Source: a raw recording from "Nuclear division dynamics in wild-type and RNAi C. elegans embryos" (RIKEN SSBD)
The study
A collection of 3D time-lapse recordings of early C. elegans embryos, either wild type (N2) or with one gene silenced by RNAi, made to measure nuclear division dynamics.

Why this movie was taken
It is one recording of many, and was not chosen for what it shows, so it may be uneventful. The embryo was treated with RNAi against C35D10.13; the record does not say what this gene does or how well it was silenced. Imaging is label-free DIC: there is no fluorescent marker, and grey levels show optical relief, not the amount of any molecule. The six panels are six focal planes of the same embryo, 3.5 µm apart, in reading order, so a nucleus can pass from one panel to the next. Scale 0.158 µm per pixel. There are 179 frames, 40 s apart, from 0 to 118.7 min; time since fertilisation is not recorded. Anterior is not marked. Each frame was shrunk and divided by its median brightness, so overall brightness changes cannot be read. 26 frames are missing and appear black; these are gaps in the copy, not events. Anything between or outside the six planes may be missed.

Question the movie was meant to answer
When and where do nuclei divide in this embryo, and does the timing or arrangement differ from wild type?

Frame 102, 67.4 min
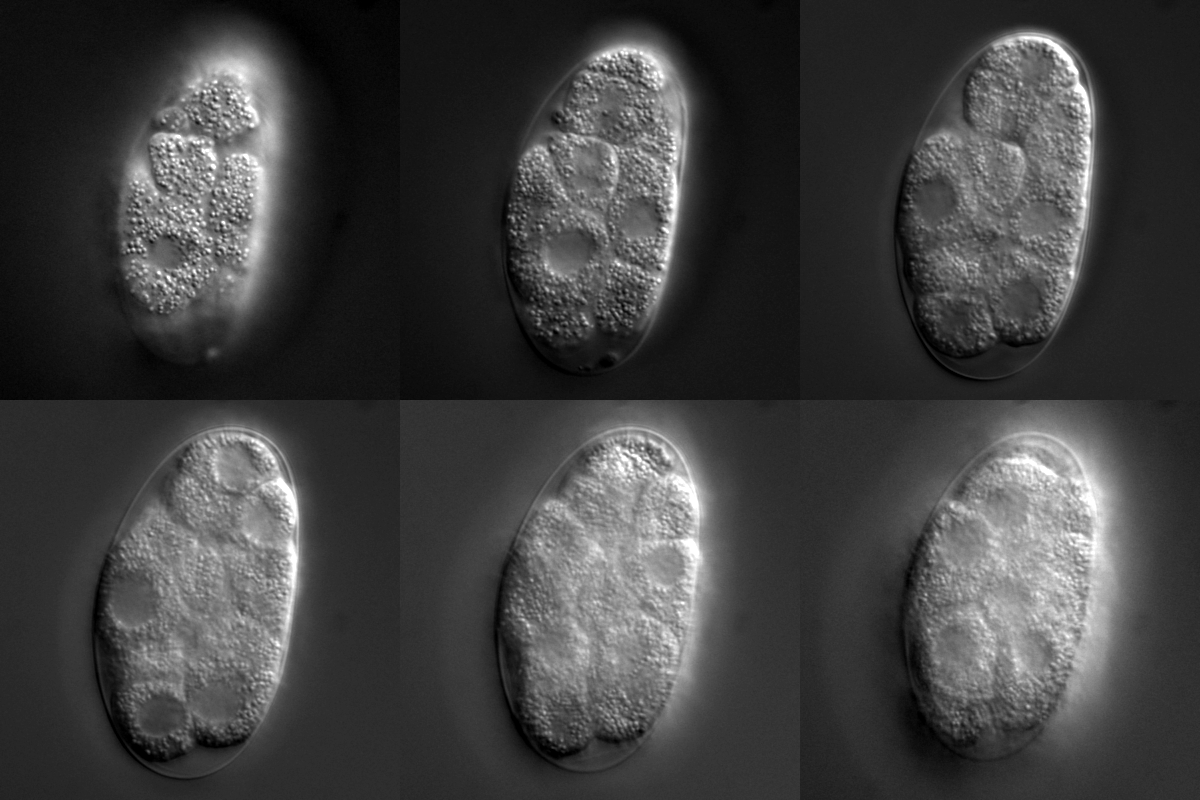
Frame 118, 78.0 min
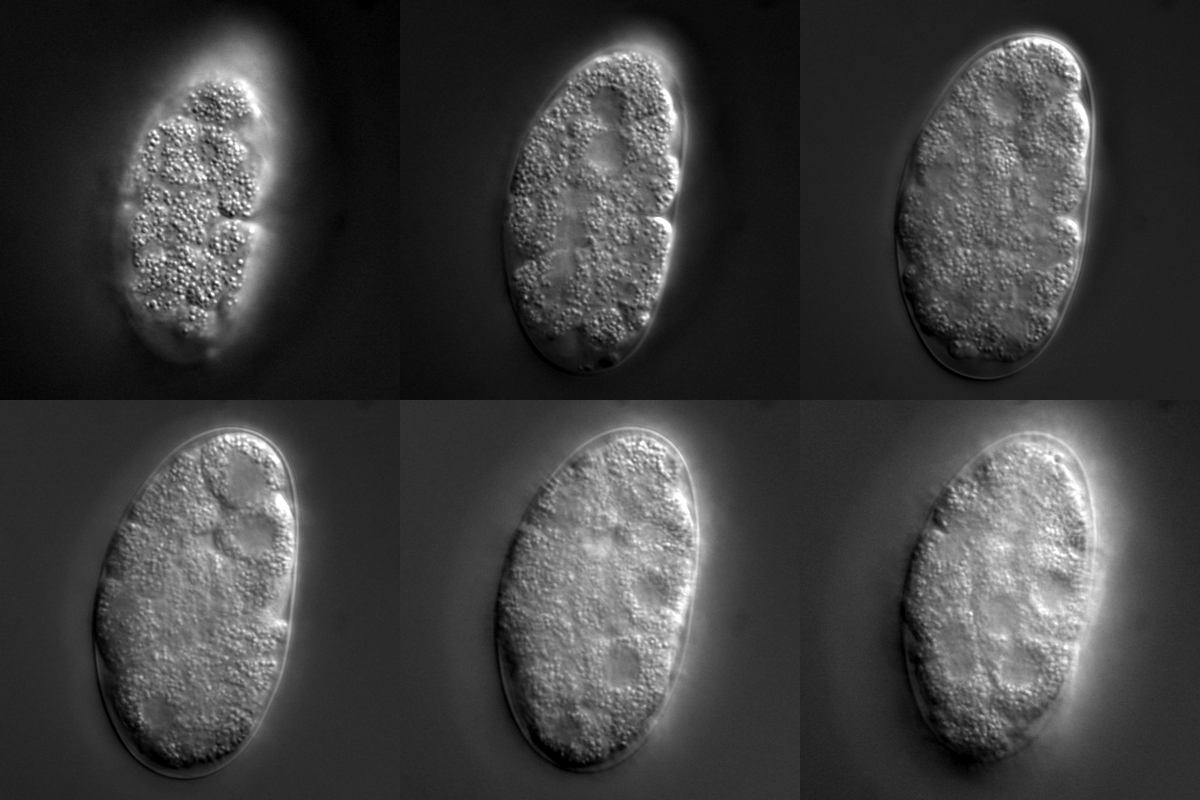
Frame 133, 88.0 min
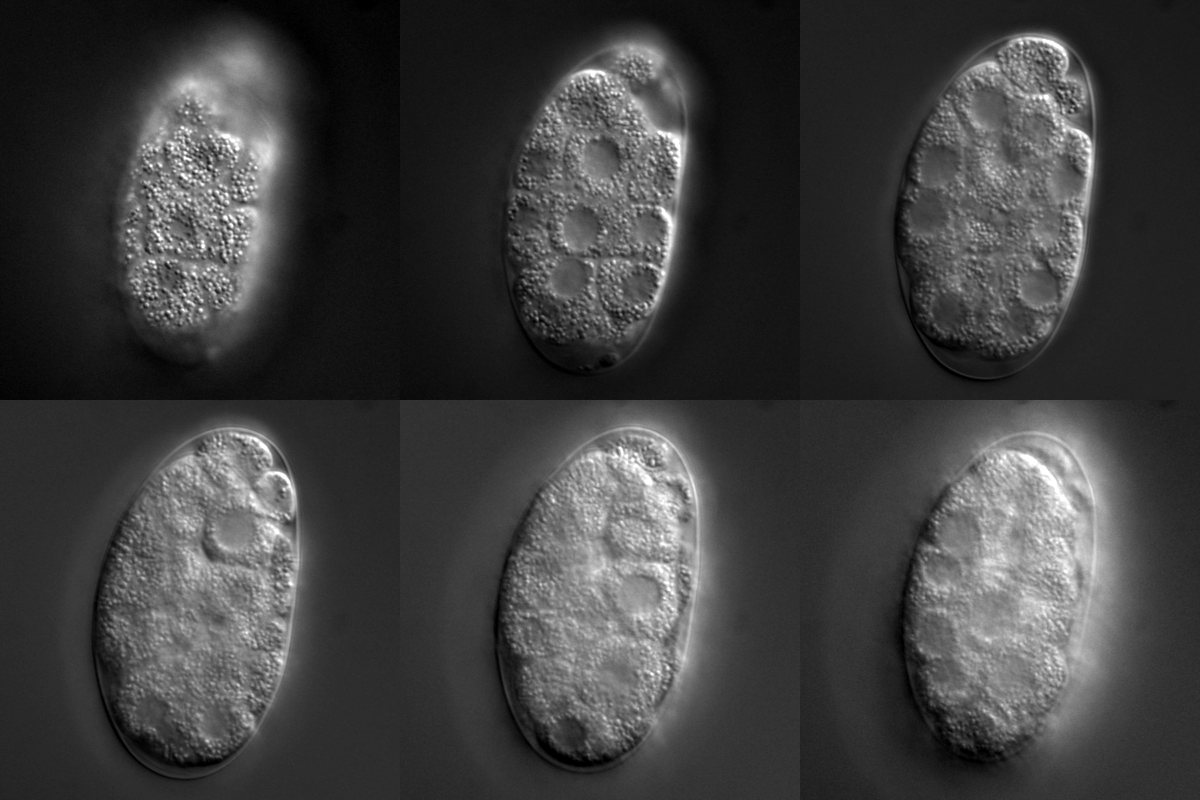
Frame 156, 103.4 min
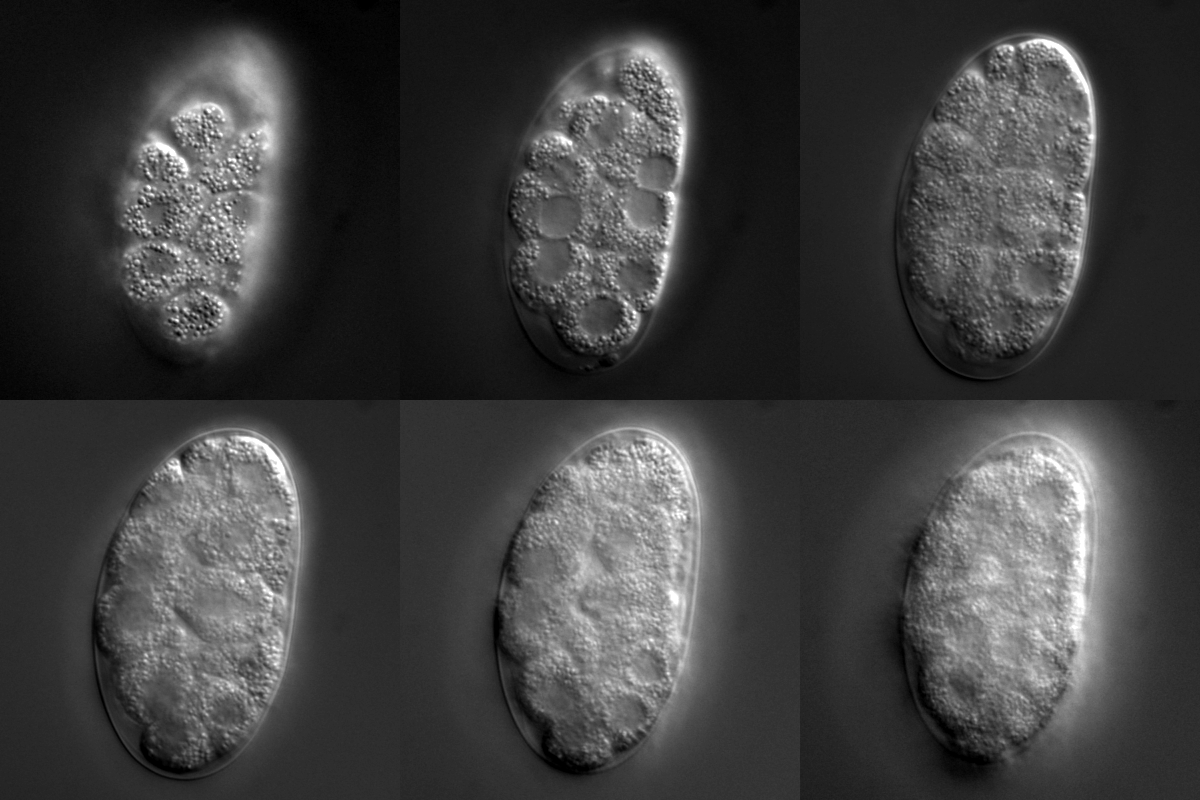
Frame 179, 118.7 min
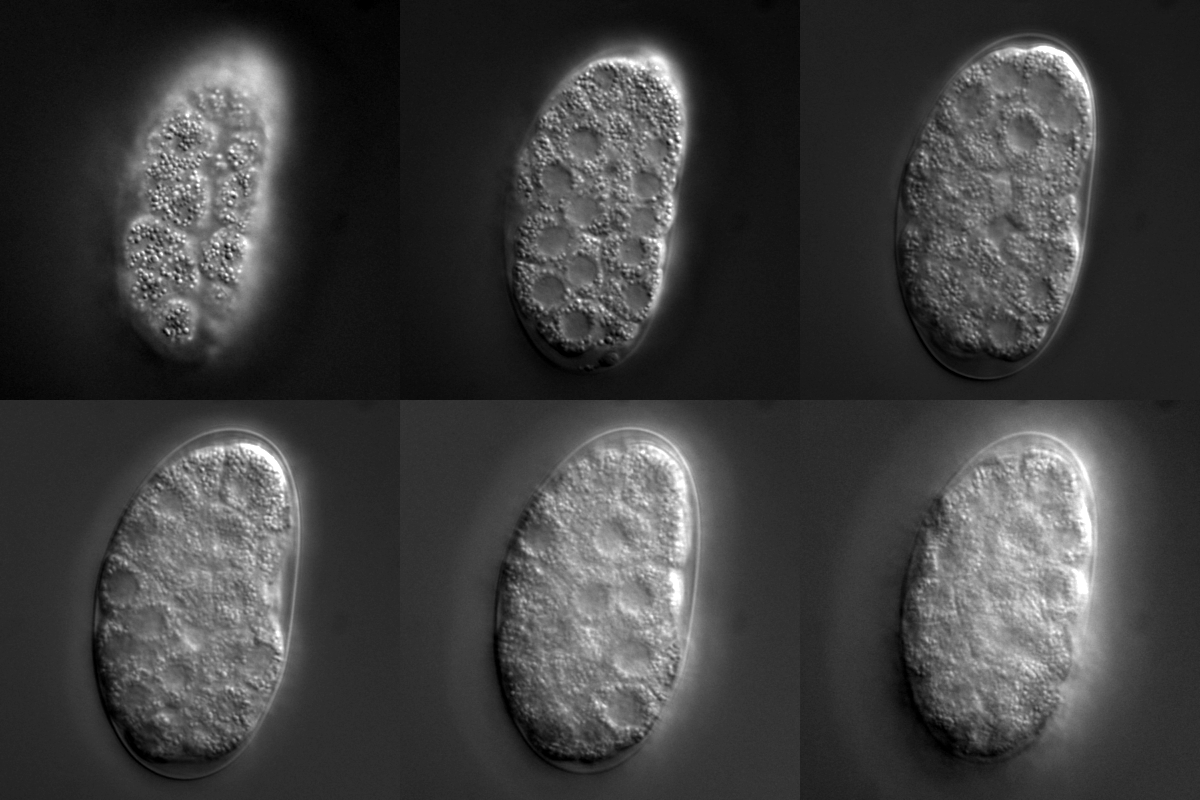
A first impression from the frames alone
The late surface division is staggered by side of the embryo, not scattered. At 104.7 min the nuclei in the row on the flank away from the presumed E cells are already angular or fuzzy, while several in the opposite row are crisp and round. By 111.4 min the first row holds smaller nuclei in more cells, while large nuclei remain in the second; by 118.7 min both rows hold small nuclei. AB relatives were nearly synchronous in earlier rounds. The delay may therefore separate sublineages, or neighbours of different tissues, before the cleft appears between the rows. Small timing differences among AB sublineages are known in wild type. The side-to-side pattern is seen in only a few cells here, and their identities are unknown.

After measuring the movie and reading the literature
One row of embryo cells divides minutes later
In one slowly developing, RNAi-treated worm embryo, three surface cells on one side began dividing about 4 to 8 minutes after three early-side neighbours; they may descend from different sister cells, but this was not proved, and the gap may not exceed normal variation.

The main limits come first: the cells were not lineaged with a label, not matched in wild type, and the second RNAi embryo was not scored. What causes the delay is untested.

The observation itself holds for six scored cells in one embryo. On the early side two nuclei lose their edges at f157-158 and a third, at the anterior tip, at about f162. On the side nearer the E cells three nuclei stay crisp until f167-168 and have broken down by about f170. A texture index gives f163, f164 and f166 against f170, f171 and f172: three of three late-side cells follow three of three early-side cells, by 4.4 min on average. By eye the clearest lag is 7-8 min. Groups were chosen after viewing and scored unblinded, and the index places two sisters 3 frames apart, almost as far as the nearest cells across the sides (4 frames).

The picture is not a strict left-right rule. Two posterior early-side cells had broken down before f156 and may be C descendants, and the tip cell is intermediate, so a rough posterior-first order on that side cannot be excluded.

Tracing gives a partial reason. Two early cells are sisters from a mother dividing at f105-118. Two late cells lie where the daughters of a neighbour, dividing 2-3 frames later, had been. These mothers seem to be sisters themselves, perhaps ABpla and ABplp. On this reading the cycles are about 28 and 34 min. The other two cells speak against a pure sublineage rule: the tip cell and one late cell may be sisters, yet they fall in opposite groups.

Is it unusual? By the same index the six cells here span 9 frames. Wild-type cells span 3 frames in one movie and 4 in another, but 10 in the latter if one early cell of unknown identity is included. That wild-type movie also shows a lengthwise row of three late nuclei. The RNAi embryo's cycle is about 1.4-1.5 times longer, which would stretch ordinary asynchrony. An effect of the gene is therefore not shown.

No projection or averaging was involved, and both sides were scored in the same planes, so excerpting is an unlikely cause; deeper cells were not scored.

The record reports no such analysis and no source article was found. The nearest paper opened, PMC4501849, measures sister asynchrony in 91 wild-type embryos. All that may be new is this cousin comparison in one embryo, so it is filed as a new case of known asynchrony.

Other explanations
1. Ordinary wild-type AB asynchrony, stretched by slow development: likely (about 65%, compatible with the above). For: the AB8-to-AB16 round to the next is about 54 frames here versus 36-38 in wild type, by eye. The full six-cell index span here is 9 frames (f163-172); other5 spans 3 frames (5 cells, f128-131) and other6 spans 4 frames (6 cells, f130-134), or 10 frames (7 cells, f124-134) if cell midL, identity unknown, is included. Against: with midL excluded, 1.4-1.5x stretching predicts only 4-6 frames.
2. Effect of C35D10.13 silencing: about 8-10%. One scored embryo, no replicate, RNAi strength unknown, and a wild-type range that may already include the span.
3. Late cells are MS or C: about 12%. MS stays in planes 5-6 and divides near f90; C is the upper midline cell dividing near f98. The earliest early-side cells (Top, L1) may instead be C descendants; not tracked through f153-155.
4. Posterior-to-anterior wave or neighbour effect: about 20%. For: on the early side the posterior Top and L1 are first and the anterior tip L4 last by eye. Against: in the late row the anterior R3 is first by the index (f170), and L3 precedes the more posterior L2.
5. Focus, roll, projection or excerpting artefact: under 5%. No projection or averaging was used; both sides were scored in the same planes, and furrows and small daughters follow breakdown. The roll across f153-155 affects tracking, not the later order. Only surface planes were scored, so deeper cells may differ.

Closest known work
Nearest: PMC4501849 (Ho et al. 2015), passages opened. Same: lineages 91 wild-type embryos, finds sister-cell division asynchrony common, gives cycle lengths for 351 cells (supplement not available here), and cites that slowed development keeps relative timings. Differs: sister pairs, not cousin groups; no statement seen on ABpla versus ABplp daughters in this round; C35D10 not mentioned in the returned passages. What is left as new is only this comparison in one DIC embryo, and its supplement may already settle it.
PMC10070942, passages opened: division timing approximately synchronous within each lineage and slightly variable between embryos; no row pattern seen.
PMC7972452, passages opened: a figure legend marks the first and last AB cell in each division round, so spread within rounds appears to be plotted; lin-5 embryos.
PMC9641140, passages opened: attributes most sister asynchrony to S-phase length; wild type.
Sulston 1983, Bao 2008 and Richards 2013 are cited there and were not opened.

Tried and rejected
Late row as MS or C: not supported by plane and timing. Divisions at f118-121 as an extra round: dropped, since frame by frame cell A shows one prolonged mitosis, f105-118. Focus as the cause: rejected. My earlier statement that order does not follow the long axis within either row is withdrawn for the early side, where a rough posterior-first order is seen. Not resolved: whether L4 and R3 are sisters, whether other6 midL is AB, and the parentage of Top and L1.

